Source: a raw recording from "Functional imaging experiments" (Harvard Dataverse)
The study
Two-photon imaging of one mushroom body output neuron type per fly (MBON03, MBON04 or MBON22) in 27 tethered Drosophila, each recorded in five 5-minute trials. Housing (single or group) and whether a second, freely moving fly was introduced vary between flies.

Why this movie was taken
It is one of many routine recordings, not chosen for its content. This adult female, head-fixed on an air-supported ball, was single-housed and never given a second fly (inferred from the label "iso-alone"). This is epoch 5 of 5, alone, 2 h after epoch 3; epoch 1 is the fly's control. No timed stimulus; walking is not shown. Neurites of MBON04 (MBON-beta'2mp-bilateral) in a single plane, three panels of one field: top, GCaMP6s (green, calcium); middle, GCaMP6s dF/F, black (0 or less) through purple and orange to pale yellow (1 or more), F0 being each pixel's 20th percentile in this movie, with dim pixels damped; bottom, tdTomato (magenta, calcium-insensitive). 300 frames, 1.00 s apart, 0 to 300.6 s from scan start, each the mean of 8 raw frames; 0.311 µm/pixel, orientation unknown. Aligned on tdTomato and smoothed; edges exposed by alignment are filled by reflection. Green and magenta contrast is fixed per movie. Focal drift, deformation and bleaching are uncorrected, so changes shared with tdTomato may not be calcium. The authors excluded the first minute because the onset of laser scanning appeared to affect fluorescence.

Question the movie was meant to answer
Does calcium signal in MBON04 neurites vary over five minutes in a fly kept alone, and if so when and where, and is any change independent of tdTomato?

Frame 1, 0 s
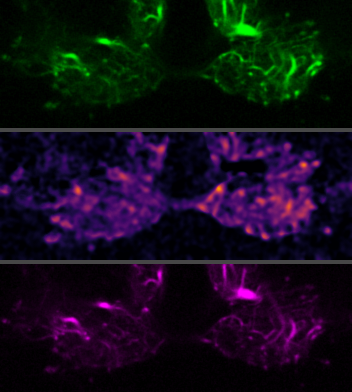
MBON04 is a mushroom body output neuron, one per hemisphere. From other work, its dendrites collect Kenyon cell input sparsely in the medial and posterior β'2 zones, while its axons are dense and reach both sides of the brain [PMC4273437]; it is classed as glutamatergic. Dopamine released in this zone can change the strength of Kenyon cell synapses, so MBON04 output can shift with experience and internal state. Here two mesh-like arbors flank the midline, joined by a thin neurite bridge that fits the bilateral wiring. One plane cannot sort dendrite from axon, and dense meshes could hold much axon, including branches of both MBON04 cells. With no companion or timed stimulus, the recording probes spontaneous activity and slow state changes in an isolated fly.

The fine neurites now report moderately raised calcium: GCaMP dF/F is above its low-percentile baseline in both arbors and the bridge, strongest in patches of one arbor and where the bridge enters it. The thick process above that arbor is brightest in GCaMP yet shows no dF/F rise. It is equally prominent in tdTomato, so its brightness probably reflects volume and reporter content, although saturation could hide a calcium change. Because scan onset can affect fluorescence and one frame cannot show tdTomato's trend, this widespread elevation is not yet evidence of neural activity.

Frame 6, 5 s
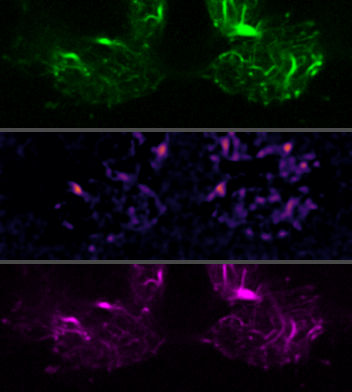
Calcium in both MBON04 arbors probably falls together over these seconds. Mesh GCaMP is slightly higher at 1 s, then drops by about a fifth on both sides, most clearly between 3 and 4 s, until only scattered patches stay above baseline at 5 s. tdTomato in the meshes falls only about 3%, so bleaching or loss of focus shared by both reporters does not explain the mesh decline. A bilateral decline within seconds fits shared drive ebbing, at a pace GCaMP6s can follow. However, in all four earlier recordings of this fly GCaMP relative to tdTomato also starts high in the arbor opposite the thick process and falls over the first 15 s, so the laser's onset, by evoking drive or altering GCaMP directly, is the likelier trigger than a spontaneous event.

The bridge is different: it loses about a third of its signal in both reporters by 3 s, so it probably slides out of the plane. The spots that remain, including the one where the bridge enters its arbor, are also unconvincing as local calcium: several fade at 3 s and reappear by 5 s, perhaps because small tissue movements shift fine neurites through the plane.

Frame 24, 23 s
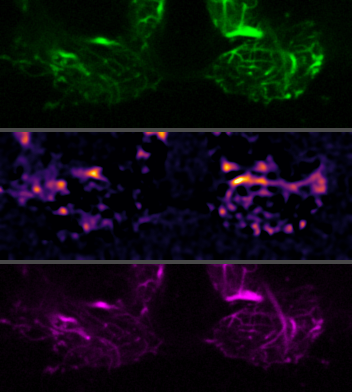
MBON04 shows no convincing calcium event here; tissue movement probably explains most of what changes. By 23 s the two arbors occupy a different optical section. The thick process above one arbor has lengthened into a bar, and fine neurites beneath it that were faint or absent at 5 s now cross the mesh, in GCaMP and tdTomato alike. The highest dF/F follows these newly exposed neurites, so it most likely reports neurites entering the plane, perhaps as the brain shifts with the fly's movements.

Before this, dF/F fell to almost nothing by 14 s, then returned at 17 s in many of the spots seen at 5 s and weakened by 20 s. Recurrence in the same places supports the earlier suspicion of small plane shifts. The bridge makes the case plainly: between 14 and 17 s it brightens by about 70% in both GCaMP and tdTomato, so its entry into the plane accounts for its rise without any calcium. A weak, diffuse rise across one arbor at 11 s, lost again by 14 s while its tdTomato changes by only about 3%, is a better calcium candidate, though small and brief.

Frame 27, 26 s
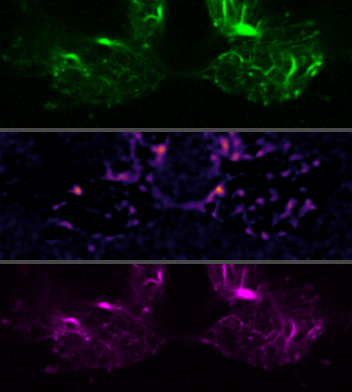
MBON04 again gives no clear calcium event; its neurites slide through the plane and then settle in another optical section. From 23 to 25 s the thick process above one arbor shortens from a bar to a compact mass, the long oblique neurite crossing that arbor fades, and a looped neurite sharpens at the arbor's midline edge, all in tdTomato as well as GCaMP. The high dF/F on the fine neurites at 23 s is almost gone by 24 s, as those neurites leave focus, which strengthens the movement explanation.

At 25 s dF/F reappears in a different set of spots and holds at 26 s, strongest where the bridge enters its arbor, on or beside the loop. The bridge brightens with it, by about a fifth in GCaMP between 24 and 26 s, but its tdTomato gains more, about a third, so its entry into the plane is enough to explain the rise and no added calcium is needed. The tissue probably shifted with a movement of the fly, but no behaviour is shown.

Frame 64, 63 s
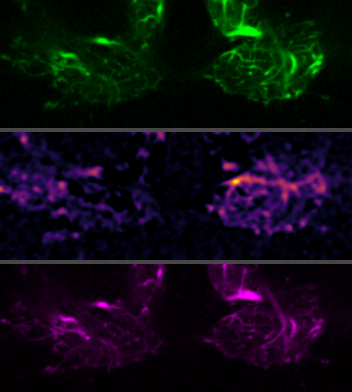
MBON04 probably starts a modest calcium rise in both arbors near 58 s, though a change of optical section dominates by 63 s. GCaMP dF/F in the bridge and fine neurites is nearly gone at 32 s, recurs at 38 s in the same places as at 26 s, and is low again at 44 s. This repetition fits small tissue shifts between two depths better than repeated local calcium events.

A faint diffuse haze at 51 s fades by 54 s. Between 55 and 58 s GCaMP then rises about a tenth in both meshes, and in the opposite arbor, whose tdTomato barely changes, it holds through 63 s. That bilateral step is the better calcium candidate. By 63 s dF/F in the arbor under the thick process is much stronger, but tdTomato also shows the thick process lengthened into a bar and branching neurites newly in focus along the arbor's upper edge, where dF/F peaks. Movement probably explains that peak, while the fainter elevation across the rest of the mesh may include calcium. The bridge is now without dF/F and its tdTomato has dimmed too, so it has probably left the plane.

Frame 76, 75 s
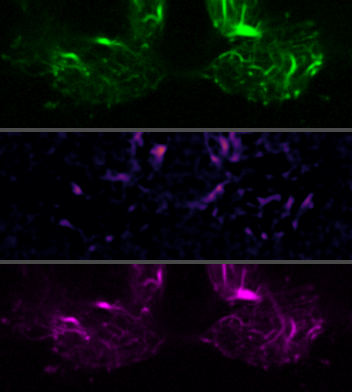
MBON04 probably lets a modest calcium elevation subside here, while its tissue keeps moving between two optical sections. The useful comparison is 63, 71 and 73 s, when tdTomato shows a similar section, with the thick process as a bar and the same neurites along the upper edge of the more active arbor. GCaMP dF/F along that edge recurs each time, as movement predicts, but the diffuse elevation through the mesh below is strong at 63 s, weaker at 71 s and nearly gone at 73 s. This strengthens the case that the mesh signal at 63 s included calcium, though an imperfect match in depth could still contribute.

At 69 s and again by 75 s, dF/F instead marks scattered neurites and the bridge's entry. By 75 s the loop is sharper and the bridge faintly clearer in tdTomato, so these spots probably report neurites returning to the plane. The rise in the processes above the arbors is ambiguous for the same reason.

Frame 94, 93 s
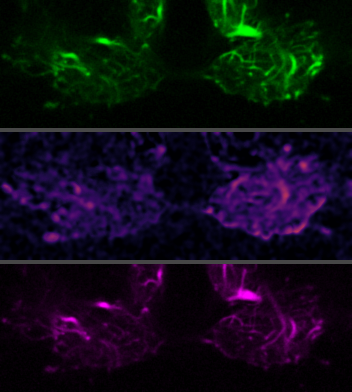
MBON04 probably raises its calcium in both arbors at the end of this interval, the strongest calcium candidate so far outside scan onset. After a small bilateral rise near 80 s that mostly subsides by 83 s, mesh GCaMP climbs on both sides from 86 s; a faint haze of dF/F covers both by 90 s. Between 92 and 93 s it jumps further, by about 12% in one arbor and 6% in the other, while tdTomato gains only 1 to 3% and shows nearly the same neurites as at 75 s. A change of section alone is therefore a poor explanation. A ramp and surge on both sides suggests shared synaptic drive, perhaps tied to walking or internal state, but neither is shown. The asymmetry could reflect unequal input or different depths in the plane.

The brightest lines need more caution: the lower rim also rose at 78 and 84 s, and the loop at the midline edge changes slightly in tdTomato, so movement may add to these peaks. The bridge may take part: its GCaMP rises by about a third between 85 and 89 s while its tdTomato does not, and it stays raised relative to tdTomato at 93 s without following the final surge. It is dim, so this is weak evidence.

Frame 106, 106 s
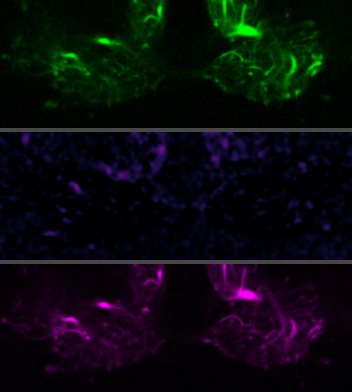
MBON04 probably completes its calcium event here, and both arbors return to baseline within about ten seconds. GCaMP dF/F stays high at 96 s, then falls: by 98 s the weaker arbor has lost about half of its rise and its haze is patchy, while the stronger one keeps a continuous diffuse signal, which thins by 100 s. By 106 s both meshes sit at or below F0. From 96 to 106 s mesh GCaMP drops 17 to 20%, whereas tdTomato drops only 4 to 7%, so the loss is hard to blame on focus or bleaching alone. This strengthens the earlier reading of a bilateral calcium rise. A fall over several seconds fits synaptic drive ebbing while calcium is cleared and GCaMP6s unbinds it; the weaker arbor may look empty sooner simply because it rose less.

Movement still adds detail. The oblique neurite peaks in dF/F at 96 s as it sharpens in tdTomato, and the isolated patches at 102 and 104 s, including those beside the thick process, probably reflect small plane shifts. The last abrupt step, from 105 to 106 s, comes with a dimming of both reporters, so a shift of the plane sharpens the end of the event.

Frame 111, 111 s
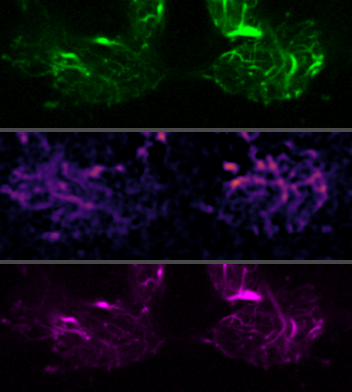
MBON04 probably starts a second bilateral calcium rise within seconds of returning to baseline, before its tissue shifts again. At 107 s the interiors of both meshes still sit near or below F0, and dF/F marks mainly thin margins, especially one arbor's lower rim, as a small displacement of the tissue would produce. By 109 s a diffuse GCaMP elevation fills both arbors and holds at 110 s, about 15% above its level at 106 s, while tdTomato shows nearly the same neurites and changes by less than 3%. Its fairly even spread fits shared drive returning to both sides. The rise is weaker than at 93 s under the thick process but nearly as large in the opposite arbor, so the balance between the arbors is not fixed, and activity fluctuates rather than making one isolated event.

At 111 s the dF/F peaks mostly report movement: tdTomato shows the thick process widened into a bar and the upper-edge branches back in focus, as at 63 and 71 s. The haze thins near the midline in the opposite arbor, but this shift prevents telling calcium decay from a change of section.

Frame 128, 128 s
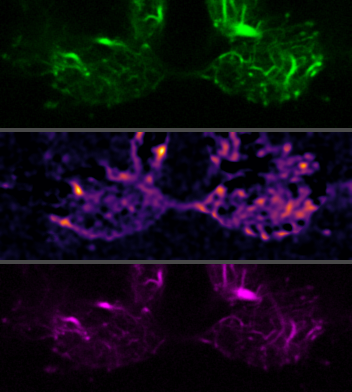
MBON04 probably lets its second calcium rise ebb, with a brief return near 114 s, and then makes a large bilateral rise by 128 s as its tissue shifts. At 111, 119 and 125 s, tdTomato shows a similar section with the thick process as a bar. GCaMP dF/F recurs each time on the upper-edge neurites, as movement predicts, but the haze through both meshes thins by 119 s and is at or below F0 across most of them by 125 s. This strengthens the case that the elevation at 109 to 111 s included calcium.

By 128 s, dF/F fills both arbors and the bridge. tdTomato shows a real change of section: the process is compact and the midline loop is sharp. The bridge roughly doubles in tdTomato as well as in GCaMP, so its signal, and probably the brightest spots, reflect neurites entering focus. The meshes behave differently: from 125 to 128 s their GCaMP climbs by about 20 to 25% while their tdTomato falls by 3 to 8%, and the similar section at 26 s gave only scattered spots. Calcium entry shared by both arbors is therefore the better explanation, despite the shift.

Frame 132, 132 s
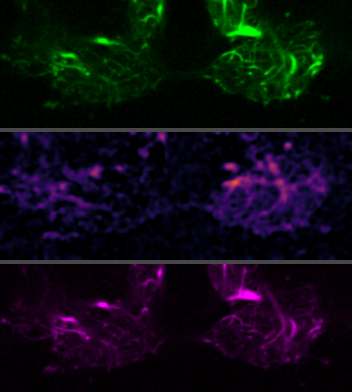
MBON04 sustains its calcium elevation in both arbors and then probably lets it ebb, with an abrupt change of optical section in between. From 128 to 130 s the section is steady: GCaMP dF/F persists in both meshes and the bridge, and mesh GCaMP falls by only 2 to 3%, so drive is probably maintained for at least two seconds.

Between 130 and 131 s tdTomato shows the thick process widening into a bar, the midline loop giving way to branches at the upper edge, and the oblique neurite sharpening. The bridge loses most of its dF/F in the same step, as its tdTomato falls by nearly half, so its earlier signal depended largely on the plane.

At 131 s haze still spans both arbors, whereas the similar section at 125 s had little. Mesh GCaMP is nearly a quarter higher than it was then, with tdTomato within about 1%, which strongly supports the calcium rise at 128 s. By 132 s the haze weakens on both sides, nearly vanishing near the midline in the weaker arbor, with tdTomato little changed. That fits falling calcium, although residual depth drift could contribute.

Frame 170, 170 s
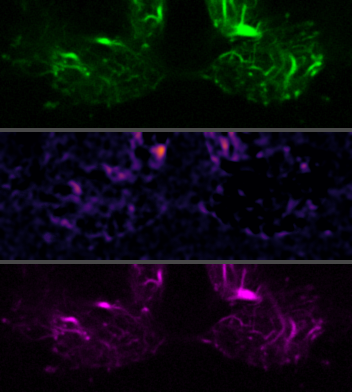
MBON04 probably makes further calcium rises near 142 s and at 162 to 166 s, the second shared about equally by both arbors. After a partial fall from 132 s, diffuse GCaMP rebuilds by 142 s, about 15% above F0 through the mesh under the thick process and weaker opposite, with tdTomato steady. By 145 and 151 s gaps open in that mesh while its upper-edge neurites and some in the opposite arbor brighten, a mismatch that fits a deeper excursion of the tissue better than stronger drive. At 154 s the opposite arbor briefly leads, and by 160 s both arbors are weak.

At 162 s GCaMP dF/F then fills both meshes; by 163 s GCaMP is 13 to 14% above its level at 160 s while tdTomato has gained only about 1%. That fits renewed shared drive. The two arbors are now close in strength, so the asymmetry at 93 s was not fixed. The bridge does not clearly join.

By 170 s most of the stronger mesh lies at or below F0, while the other keeps patches. Calcium has probably fallen, but the plane also shifts between 166 and 168 s: the thick process is more compact and tdTomato dims, so movement speeds the apparent fall. The signal in processes above the arbors probably reflects this movement.

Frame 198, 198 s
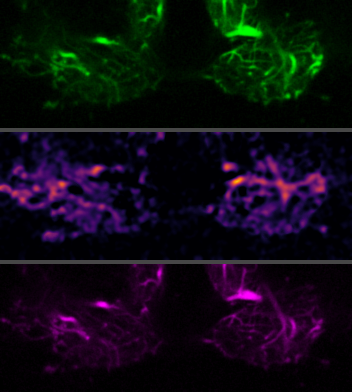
MBON04 probably makes a bilateral calcium rise from 172 s that ends by 185 s, returns partly, then rises again by 198 s, when movement supplies the brightest detail. By 174 s GCaMP haze fills both meshes, and the bridge brightens more in GCaMP than in tdTomato, a weak sign that it joins. The two sides then part: the arbor under the thick process thins by 180 s, while the opposite arbor stays raised and peaks near 181 s, about 10% above its level at 170 s with tdTomato up only 4%. By 185 s the first mesh lies below F0 and the second has fallen too. Unequal input to the two arbors, or slightly different depths, could separate them. At 189 and 193 s a haze returns over most of the opposite mesh and about half of the other.

By 198 s dF/F is high in both arbors. The thick process has widened into a bar and branched upper-edge neurites have entered focus in tdTomato, explaining the strongest lines. Yet mesh GCaMP is nearly a fifth higher than in the similar section at 125 s, with tdTomato no brighter, which favours added calcium. The bridge stays out, and its dimmer tdTomato shows it has left the plane.

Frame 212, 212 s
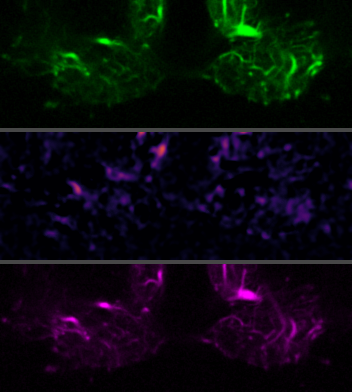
MBON04 probably makes another brief bilateral calcium rise, building from 203 s, strongest in one arbor at 207 to 209 s and over by 212 s. The best evidence comes from 200, 207 and 212 s, when tdTomato shows a broadly similar section, with the thick process compact. GCaMP dF/F is sparse at 200 s, fills the mesh of the stronger arbor at 207 s, and leaves only a weak lateral patch there by 212 s. The opposite arbor shares the diffuse rise from 203 s and is at its strongest near 206 s before becoming patchier, perhaps from unequal input or depth. A rise and fall within about ten seconds again fits fluctuating shared drive.

At 209 s the tissue swings into the bar section for about a second, and dF/F along the upper-edge neurites reaches its highest in the interval. tdTomato brightens by about 15% in that arbor as well, so movement supplies the sharp lines; the lower mesh is also raised, as expected if the plane sampled neurites still rich in calcium. By 210 to 212 s both the lines and the haze fade. The spots at the bridge's entry and lower rim at 207 s probably also mark neurites crossing the plane.

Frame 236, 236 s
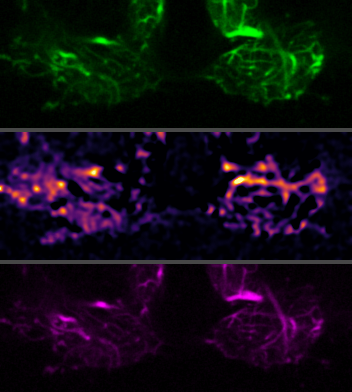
MBON04 probably makes several small bilateral calcium rises here, the last beginning just before a change of optical section produces the sudden bright signal at 236 s. The first is clearest at 214 s, when GCaMP haze fills both meshes, about a tenth above its level at 212 s against roughly 5 to 8% for tdTomato, and it lingers to 217 s. It sinks by 221 s, returns near 225 s with tdTomato little changed, and is almost gone from 231 to 233 s. The rises are smaller than those near 128 and 164 s but resemble them in spread and pace, so weak shared drive is a fair reading. The hooked neurite in the weaker arbor recurs at 212, 224 and 228 s, as small plane shifts would produce.

By 235 s diffuse GCaMP is again about a tenth above its level at 233 s in both arbors, while tdTomato shows the same section and changes by 2 to 3%. At 236 s tdTomato then shows the thick process as a bar, the midline loop replaced by upper-edge branches, and an arc of neurites newly in focus low in the opposite arbor. The dF/F peaks follow these structures, so movement explains the sharp lines, on top of a calcium rise that was already under way.

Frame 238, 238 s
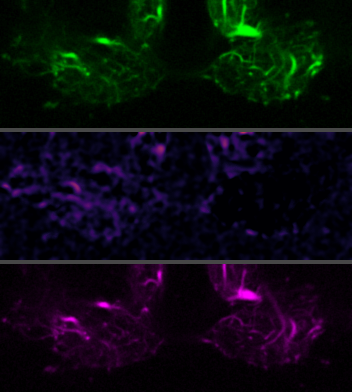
MBON04 returns to its calcium baseline in the arbor under the thick process, while the opposite arbor stays modestly raised. Within one second the bright dF/F lines along the upper-edge neurites collapse as tdTomato shows the thick process becoming more compact and those branches leaving focus; by 238 s the midline loop is back. So steep a fall, in step with the shift, fits a change of plane better than calcium decay alone. Calcium probably also falls there: by 238 s the mesh interior is at or below F0, about 13% dimmer in GCaMP than at 235 s, when tdTomato showed a similar section only 3% brighter.

The opposite arbor behaves differently. A diffuse haze remains through its mesh at 237 s and weakens by 238 s, but GCaMP there is still about 7% above its level at 233 s with tdTomato nearly unchanged. Unequal drive to the two arbors is plausible, although their depths in the plane may also differ. Faint signal in the bridge at 237 s and in processes above the arbors at 238 s probably reflects the returning section.

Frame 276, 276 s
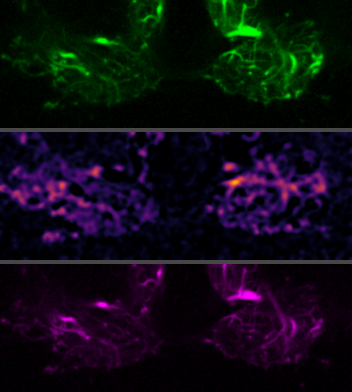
MBON04 keeps producing brief calcium rises, which begin in one arbor and then spread across both, while its tissue repeatedly moves into the bar section. From 240 to 244 s the arbor opposite the thick process makes one of its largest rises: GCaMP reaches almost a fifth above F0 at 242 s with tdTomato unchanged, while the other mesh rises much less. Shared drive alone would not predict this, so input to the two sides, or their depth, probably differs. By 246 s the mesh under the thick process is back below F0.

A bilateral haze then builds by 253 s and holds to 257 s without matching tdTomato brightening, is gone by 259 s, and after a further bar excursion both meshes are near F0 at 265 s. Diffuse signal refills both from 269 s and is strongest at 273 to 275 s, again with tdTomato nearly flat, so another shared rise lasting several seconds is likely.

At 244, 263 and 276 s, tdTomato shows the thick process widened and the upper-edge branches in focus, and the sharpest dF/F falls on the same lines each time, as movement predicts. Similar sections carry unequal haze, low under the thick process at 263 s and raised at 276 s, which favours real changes in calcium. The bridge does not clearly join these rises.

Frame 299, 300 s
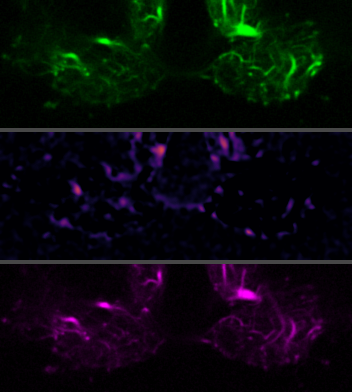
MBON04 probably makes two more bilateral calcium rises, near 285 and 291 s, then falls to baseline by the end of the interval. tdTomato shows broadly the same section, with the thick process as a bar, from 276 to 292 s, yet the GCaMP dF/F haze through both meshes weakens by 278 s, fills them again at 285 s and mostly disappears by 288 s, especially under the thick process. By 291 s it has returned just as strongly, about 15% above F0 on both sides with tdTomato within a few per cent, and it is already fading at 292 s. Rises and falls over a few seconds without matching tdTomato changes fit fluctuating shared drive. The upper-edge neurites outlast the haze at 288 s, so plane position probably supports part of their signal.

After a slow decline to 298 s, the tissue returns by 300 s to the compact-process section: the midline loop is back and the bridge is clearer in both reporters, so its dF/F and that of the processes above the arbors probably reflect movement. The mesh under the thick process lies at or below F0 although its neurites stay visible in tdTomato, which suggests low calcium, but tdTomato also dims by 3 to 7% in this last step, so movement deepens the fall. The cause of these rises remains unknown without walking data.

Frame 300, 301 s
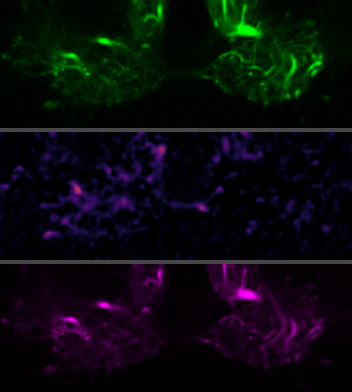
MBON04 stays close to its calcium baseline in the last second, with a slight rise in both arbors. GCaMP gains about 7% on each side while tdTomato gains 1% or less and shows nearly the same neurites. The rise is visible mainly in the arbor opposite the thick process, where a faint dF/F haze now links the scattered spots; the arbor under the thick process started below F0, so most of its gain leaves it at or below zero in dF/F. A step on both sides would fit a small return of shared drive, but one second at the end of the recording cannot be told securely from a subtle tilt in depth or frame-to-frame fluctuation.

The bridge supports some movement: its dF/F was a broad, blurred band at 300 s and is now a thin line ending at the bridge's entry, with little change in its overall brightness in either reporter. The tissue was probably still settling during the earlier average, so the bridge signal is not good evidence of calcium passing between the two sides.

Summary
MBON04 is known to collect Kenyon cell input in the β'2 zones and send it on through dense bilateral axons [PMC4273437], so its calcium should partly follow shared synaptic drive. Here, two neurite meshes flanking the midline rose and fell together every few to tens of seconds, with GCaMP swings of about 10 to 25%. The early elevation fell within 5 s and probably reflects scan onset, since the fly's earlier recordings start similarly. The largest later rise came at 127 to 131 s. Others were clear at 93 to 96, 109 to 114, 162 to 166 and 206 to 209 s, and smaller ones were probable near 58, 142, 174, 214, 225, 235, 242, 253 to 257, 274, 285 and 291 s. Rises became more frequent after about 85 s: typical mesh GCaMP was 5 to 12% higher late than before 80 s while tdTomato faded by about 10%, though slow depth drift could contribute. Activity was near baseline at 300 to 301 s, as at several earlier moments. Tissue movement added sharp bright lines, as at 23, 209 and 236 s.

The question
Largely yes. MBON04 calcium probably varies through both meshes, independently of tdTomato. The best evidence is 93 to 106 s, 106 to 110 s, 125 to 131 s, 160 to 164 s and 285 to 291 s, when mesh GCaMP changes by 10 to 25% with much smaller, or opposite, tdTomato changes. After allowance for tdTomato, depth and slow drift, the two meshes still covary (r about 0.8), whereas the processes above them do not share the fluctuation, so it belongs to the meshes and not to the laser or detector. Local spots and lines cannot be assigned to calcium because they follow neurites entering focus. Similar mesh fluctuations occur in this fly's four earlier recordings, so nothing here is special to the last epoch. Without walking data or group-housed flies, the movie cannot identify their cause or an isolation effect.

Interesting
1. The meshes covary but the balance shifts: about equal at 164 s, while the arbor opposite the thick process dominates at 181 and 242 s. With one MBON04 per hemisphere and axons on both sides [PMC4273437], each mesh may mix branches of both cells, which would couple the sides even if inputs differ. Confidence is high for covariation, low for its source. Labelling a single MBON04 and imaging both sides in volume would test this.

2. The tissue slides through a continuous range of depths and revisits the bar section at 63, 111, 131, 209, 236 and 276 s. Muscle contractions or posture could move the brain. Confidence is high for recurrence, low for cause. Walking also raises activity in glutamatergic neurons broadly [PMC10168698], so simultaneous video of legs, abdomen and proboscis could show whether movement and calcium share a trigger.

3. The bridge mostly reports focus: at 17 and 128 s its tdTomato rises as strongly as its GCaMP. A small GCaMP excess at 87 to 98 and 172 to 178 s hints that the crossing neurite joins some rises. Confidence is low because it is dim. Volumetric calcium imaging would decide.

